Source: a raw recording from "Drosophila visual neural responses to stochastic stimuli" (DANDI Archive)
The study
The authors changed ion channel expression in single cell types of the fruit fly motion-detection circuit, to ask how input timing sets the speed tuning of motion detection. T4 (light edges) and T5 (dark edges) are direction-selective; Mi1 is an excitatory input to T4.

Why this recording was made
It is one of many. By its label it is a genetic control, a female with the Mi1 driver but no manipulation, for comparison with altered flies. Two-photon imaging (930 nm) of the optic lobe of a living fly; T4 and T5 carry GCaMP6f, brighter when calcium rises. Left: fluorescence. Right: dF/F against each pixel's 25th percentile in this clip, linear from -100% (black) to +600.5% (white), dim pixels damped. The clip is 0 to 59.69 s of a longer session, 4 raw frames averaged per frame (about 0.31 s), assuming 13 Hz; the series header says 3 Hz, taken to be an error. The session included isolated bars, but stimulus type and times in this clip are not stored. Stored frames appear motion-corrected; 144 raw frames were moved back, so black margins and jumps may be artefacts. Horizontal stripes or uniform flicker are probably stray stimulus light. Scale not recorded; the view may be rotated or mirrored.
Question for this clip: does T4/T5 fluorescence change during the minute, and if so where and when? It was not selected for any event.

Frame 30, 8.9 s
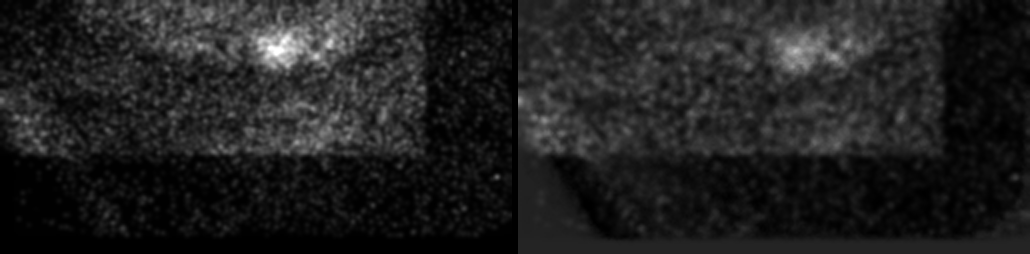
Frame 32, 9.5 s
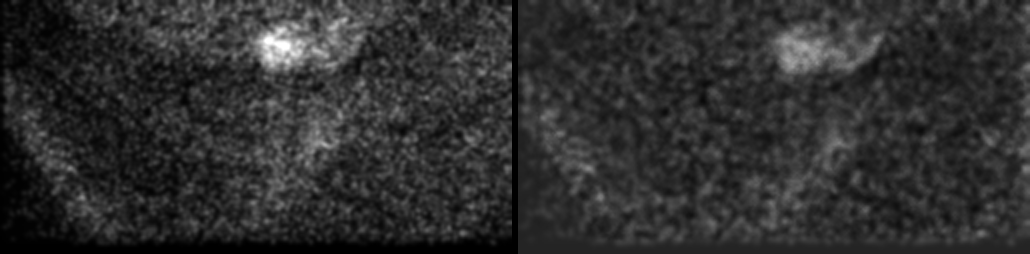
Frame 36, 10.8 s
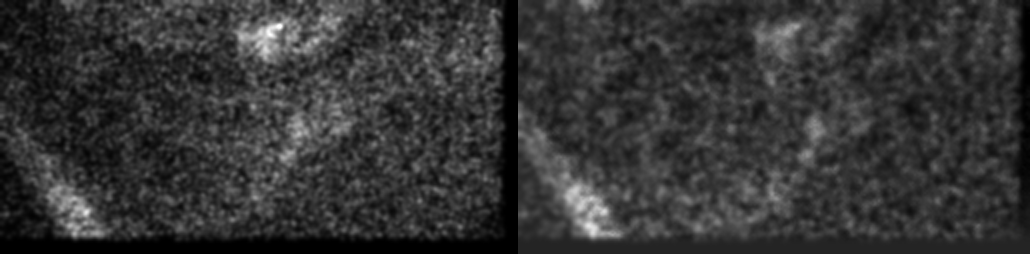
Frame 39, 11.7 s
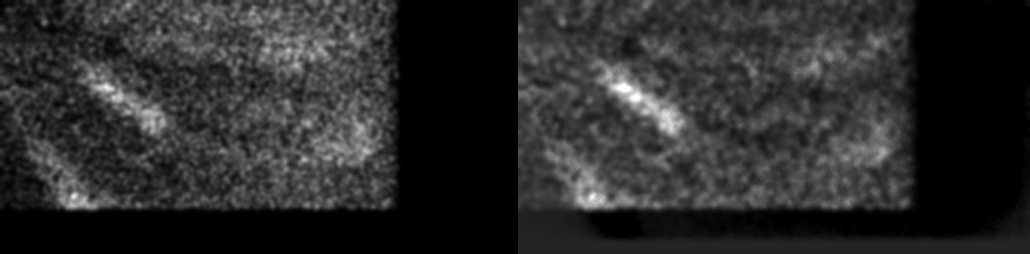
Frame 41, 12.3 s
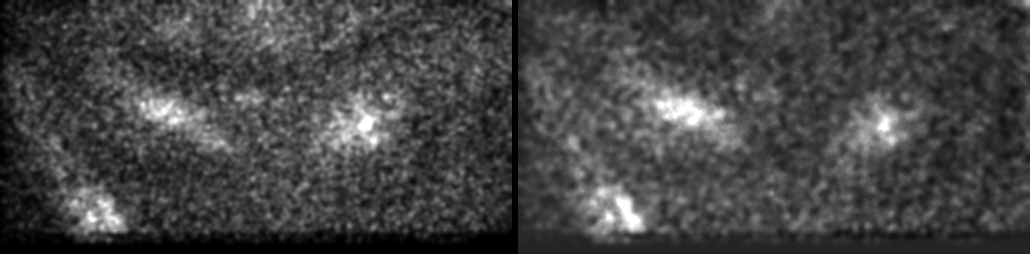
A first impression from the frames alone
The oblique margin responds strongly only while the haze rises; the curved bands respond on both rises and falls. Seen: the margin is strong at about 9.2-12.6, 33.5-36.9 and 57.2-59.7 s, all during haze rises. In the falls (21.5-27.5 and 44.5-50.5 s) curved bands are active, but no comparable margin response appears; its weak rise at 28.0-29.2 s follows the fall. Known: T4 dendrites lie in the medulla and T5 dendrites in the lobula, while terminals of both share lobula plate layers. Inference: the margin may be a T4-only compartment, such as the T4 dendrite layer, and the bands mixed terminals. This would give a way to separate T4 from T5 that the notes thought unavailable. There are only three rises and two full falls, and a dark edge may simply have missed the margin's receptive fields or been non-preferred.

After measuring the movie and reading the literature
Edge layer answers light edges, barely dark ones
A slanted strip at the edge of the labelled tissue lit up in all three rises of stray stimulus light and in neither of two falls, whereas several nearby bands also gave weaker responses to the falls; this fits, but does not prove, that the strip is the known input layer of the light-edge cells.

T4 cells report moving light edges and T5 cells dark edges. Their dendrites lie in different neuropils, but their terminals share the lobula plate (established). The first reader saw an oblique strip at the tissue edge that was active when stray stimulus light rose and not when it fell, and suggested a T4-only compartment.

The tests that would settle that suggestion could not be run: there is no z-stack, T4-only driver, stimulus log or later session. What follows concerns the activity pattern; cell identity and edge polarity are inferred.

The asymmetry is real in this clip. The strip responded in three of three rises and neither of two falls: +197, +129 and +159 units against +7 and +6, within noise. It holds with anatomy-drawn regions and without haze subtraction, and is plain in frames with no lost margin. In all three rises the peak moved from the top to the bottom of the strip within about 2.5 s, as in a retinotopic sheet, although rise 2 has missing frames and rise 3 is truncated.

The stated contrast is too sharp. OFF-to-ON ratios are 0.03-0.10 in the strip, but 0.14 and 0.27 in two of six band regions; the other four are 0.35-1.23. The whole field is ON-biased. Band responses to falls are small in this fly and stand out only after haze removal, although they are visible as local patches. A weak strip response at 28.9 s lies outside any rise. The third rise repeats the first, so there are about two light conditions.

Five other movies were opened and two show a similar strip. In one (CT1 cac RNAi) it is silent to falls, fully sampled for one of the two, while bands respond. In the other (CT1 driver control) it answers falls at 44-60% of its response to rises. Silence to falls thus repeats in one of two; a lower OFF/ON ratio than every measured band holds in two of two, three of three with this clip. The flies differ in genotype and the strips were matched by appearance.

The best account is the T4 dendrite layer of the medulla (about 60%). A generally weak OFF signal, missed or non-preferred dark edges, and a different structure remain. Averaging or motion correction would not create the rise responses.

Nothing here is new in principle: PMC10673857 imaged T4 dendrites in the medulla and T5 dendrites in the lobula from one driver to tell them apart, with the same polarity. The source paper could not be read.

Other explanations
1. Weak OFF/T5 signal throughout this fly or plane, the margin being the low end of a field-wide ON bias (about 20% as the whole account). For: median index 0.48; right band 0.14 against margin 0.03-0.10; raw band OFF peaks tiny. Against: other4's margin is silent to falls while its bands respond strongly to them, even without haze subtraction.
2. Dark edges missed the margin's receptive fields or were non-preferred (about 12%). For: only two falls, unknown directions. Against: the haze falls fully; rises 1 and 2 give different band patterns yet both drive the margin; a T4 dendrite layer would mix all direction subtypes (established knowledge). Not testable further here.
3. Cell bodies, a tract or another neuropil edge (about 7%). Ordered travel argues against cell bodies; other6's thick margin with OFF responses argues for keeping it.
4. Haze, motion or processing artefact (about 1% for the rises). Projection: none, single-plane frames. Averaging of 4 raw frames (0.31 s) can blur but not create an ON/OFF difference lasting seconds; a very brief OFF event could be diluted. Excerpting limits the count to 3 rises and 2 falls and cuts rise 3. Motion shifts remove margin pixels mainly in the rises, so they work against the finding. Haze subtraction does not make the rises (present raw) but it does make the small band OFF peaks in main stand out.

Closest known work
Nearest: PMC10673857 (passages opened). T4 dendrites in the medulla and T5 dendrites in the lobula were imaged from one shared driver, described as places where the cells can be unambiguously identified; T4 regions preferred ON edges, T5 regions OFF edges. Same: a compartment separates T4 from T5 with the predicted polarity. Differs: known anatomy, stimulus timing and jRGECO1a there; here inferred anatomy and GCaMP6f. Left as new: nothing in principle, only that one unannotated deposited clip appears to contain such a layer.
PMC7069908 (passages opened): review; T4 in medulla layer 10 and T5 in the posterior lobula; T4 gives little or no response to OFF edges (citing Maisak 2013).
PMC5582866 (passages opened): same anatomy and polarity, recorded in the lobula plate with dark or bright stimuli.
PMC13211874 (passages opened): T4 and T5 axon terminals extracted from GCaMP6f recordings and reported separately.

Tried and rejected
The first other4 edge-index map had a rectangular red block at its left border caused by missing pixels; rejected and replaced by raw traces with valid-pixel fractions. The first other4 haze ROI was contaminated by bands; replaced in a check. My earlier comparison of other6 margin and bands mixed two methods; repeated with one measure in a check, where the band ratios fell from 0.9-1.2 to 0.72-0.99. ROIs in checks were partly chosen by response; a check uses ROIs drawn on the mean image. My earlier description of haze timing as shared was narrowed after correlation. Strips in other6 found no ON-only sub-layer. The 28-29 s bump could not be assigned (map r up to 0.37 with rises, about 0 with falls).

